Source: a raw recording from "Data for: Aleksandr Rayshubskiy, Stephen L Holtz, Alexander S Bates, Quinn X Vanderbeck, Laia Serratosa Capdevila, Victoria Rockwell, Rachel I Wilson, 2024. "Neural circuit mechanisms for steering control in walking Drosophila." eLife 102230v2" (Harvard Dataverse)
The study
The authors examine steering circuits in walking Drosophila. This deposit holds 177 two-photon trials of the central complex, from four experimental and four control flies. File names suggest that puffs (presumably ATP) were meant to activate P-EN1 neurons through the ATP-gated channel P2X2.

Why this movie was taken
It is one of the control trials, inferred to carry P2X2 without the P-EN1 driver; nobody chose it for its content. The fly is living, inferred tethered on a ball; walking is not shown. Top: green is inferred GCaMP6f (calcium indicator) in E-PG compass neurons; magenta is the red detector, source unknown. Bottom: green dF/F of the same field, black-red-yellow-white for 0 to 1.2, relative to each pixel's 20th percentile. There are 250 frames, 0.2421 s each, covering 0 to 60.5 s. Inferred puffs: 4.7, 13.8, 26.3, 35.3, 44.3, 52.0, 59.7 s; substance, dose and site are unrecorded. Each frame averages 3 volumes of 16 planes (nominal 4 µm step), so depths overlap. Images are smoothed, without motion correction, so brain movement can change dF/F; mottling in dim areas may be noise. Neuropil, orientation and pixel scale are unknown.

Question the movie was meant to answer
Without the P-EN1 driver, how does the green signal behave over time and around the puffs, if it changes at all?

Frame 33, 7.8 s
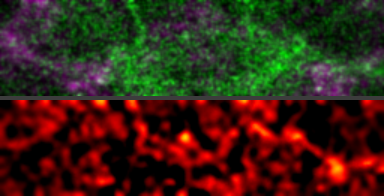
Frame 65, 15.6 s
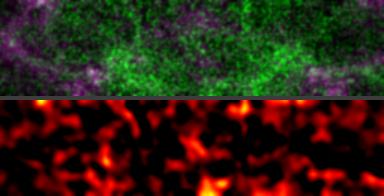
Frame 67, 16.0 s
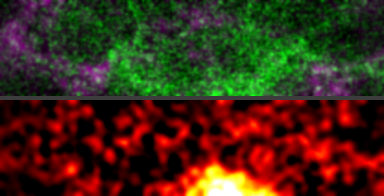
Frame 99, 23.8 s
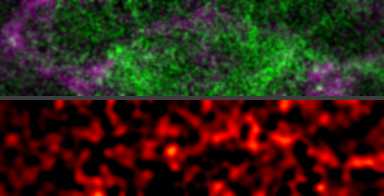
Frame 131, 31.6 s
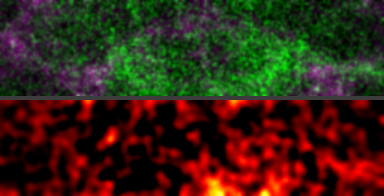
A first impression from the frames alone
E-PG bouts recur about every five seconds for eight cycles despite irregular puffs. The notes place bout peaks near 6.8, 11.7, 16.3, 21.9, 26.7, 32.3, 37.4 and 41.8 s, a spacing of about 4.4-5.6 s, while the inferred puffs are 7.7-12.5 s apart. A compass bump has no known intrinsic rhythm and should follow heading. Steady turning that brings the bump past this site once per rotation would fit, at about 72 degrees per second by arithmetic. An arousal rhythm or another periodic state could look the same. Eight events are few, and each multi-peaked bout was reduced to one chosen peak.

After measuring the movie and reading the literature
Fly compass signal returns every five seconds
In two of two recordings opened from one control fly, activity in the brain's compass neurons kept returning to nearly the same spot, about every five seconds in one and every seven in the other; a compass signal moving around its ring as the fly turned is the likeliest reason, but walking data to test that are not in the movies.

The test that would settle the cause, ball yaw against bump position, cannot be run here, and the test of travel direction did not show consistent one-way movement. What follows is firm on timing and tentative on mechanism.

E-PG neurons carry an activity bump around the ellipsoid body that follows heading. The first reader saw signal return about every five seconds in a control fly. The pixels agree: 8 of 8 listed bouts are found, 4.6-5.6 s apart, CV 0.076. Allowing for choosing the best eight of eleven, random trains match with probability at most 0.003. After 42 s timing loosens and bouts shift left; the pooled wide-edge trace is not periodic over the full minute.

Of five other movies, one shows it clearly: trial 7 of the same fly, nine bouts 6.7 s apart, CV 0.09. It is clear in one of three control flies.

Movement and red signal are not wholly clean. Displacement has a weak component near 5 s and weakly leads the bouts; red correlates 0.35 with green here and 0.63 in trial 7. Both are small beside the green change, and bout-triggered displacement is not significant (p=0.57). In this movie six of six puffs precede a wide-edge peak within 2.4 s, but bouts outnumber puffs and trial 7's phases are scattered. Since puffs were timed by hand, they may partly follow the bump; this is untested.

In trial 7 the left and mid-right regions alternate (r=-0.55), left being higher mid-cycle in 8 of 8 cycles. A single synchronous flash is therefore excluded there. Three of nine bouts visibly sweep left, and bouts last about a quarter of the period in both trials, as a 90-degree bump lapping steadily would. Against laps, left activity rises after only 4 of 8 bouts in trial 7, one bout enters and leaves on the same side, and in the main movie alternation is not significant (p=0.29).

I infer that a bump passes this site repeatedly (78%), with laps from sustained turning the single likeliest form (43%), back-and-forth excursions next (27%). Projection through depth and the field edge could make either look like blinking. The source paper already says the bump often moves spontaneously, and bump tracking of turns is known. What is left is the regular return in two trials of one fly, which is a modest addition and a caution about apparent puff-aligned changes in controls.

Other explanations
1. Back-and-forth excursions, as in turn-and-return steering. For: inconsistent direction (4 of 8 bouts in trial 7 have more left activity after than before); the 47.5 s bout enters and leaves leftward. Against: cycle average moves one way in trial 7. About 27%.
2. Periodic change of bump amplitude at a fixed place (arousal or other state). For: main shows no significant left-right alternation and neither region is elevated in 55% of frames. Against: alternation in trial 7; sites change late in main. About 13%.
3. Internal rhythm moving the bump without turning. Not excluded, no positive evidence; period differs, 5.0 and 6.7 s, in one fly. About 8%.
4. Brain movement or optics. For: displacement has a weak component near 5 s and weakly leads the bouts; red correlates 0.63 in trial 7. Against: local blob up to about 1.4 dF/F in main and 1.8 in trial 7, about 1 px movement, no significant bout-triggered displacement (p=0.57). The movement could itself reflect behaviour. About 5%.
5. Puff-driven. For: in main 6 of 6 puffs precede a wide-edge peak within 2.4 s. Against: mid or left bouts outnumber puffs (11 against 7 in main, 9 against 7 in trial 7); 5 of 6 puff intervals in main hold two bouts; phases are scattered in trial 7. Methods say puffs were timed by hand to maximise bump jumps, so puffs may partly follow the bump; untested. About 3%.
6. Chance regularity or peak picking. Against: p at most 0.003, and trial 7 p 0.00003-0.001. About 1%.

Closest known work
Nearest: PMC12279373 (opened, passages): same dataset; reports that the bump often moves spontaneously, controls included. PMC5440168 (opened, passages): the E-PG bump moves round the ellipsoid body and tracks turns in darkness, with drift; the mechanism proposed here. What is left as new is only the regularity of return in two trials of one fly; neither paper's passages read describe it. PMC9178272 (opened, passages): individual flies have turn biases, some extreme, and maze bias correlates with circling bias in open arenas; makes one-way turning plausible; no compass imaging. PMC10881393 (opened, one term search): E-PG heading and goal steering; nothing on periodic rotation found. PMC13724273 (abstract only): slow oscillation in dorsal fan-shaped body sleep neurons; a different cell type. Seelig and Jayaraman 2015 is cited from those papers and was not opened.

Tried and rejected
Phase correlation failed on a version argument; replaced by windowed cross-correlation, which slightly underestimated a known shift (1.27 and 2.21 px of 1.5 and 2.3). Phase-locking of bouts to the 0.6 Hz tissue movement (R=0.73, p=0.07) not accepted. Centre-of-mass direction test not significant. The circular-roll test of cycle phase in a check was discarded: rolling a periodic trace against its own cycle is not a valid null (it returned p=0.39 for the obvious mid-right peak in main); only cycle-by-cycle signs are used. Per-pixel lag maps mostly showed zero lag within the blob. Wide-edge autocorrelation over 60 s was null.

Could the processing have made it? Three-volume averaging (0.242 s) and smoothing cannot by themselves make a 5 s rhythm with bouts lasting several frames; aliasing of a faster tissue rhythm was not tested but should not be confined to one blob. The dF/F panel was not used for the traces. Depth projection and the field edge could make a moving bump look like a blinking spot, or hide where it goes. Only 2 trials of this fly, out of 177 trials in the deposit, were seen, each 60 s.

Not run: ball yaw alignment (no data), puff-to-bout latency against chance, bleed-through test, further trials of fly 01. All ten searches were used; they match only titles and abstracts.

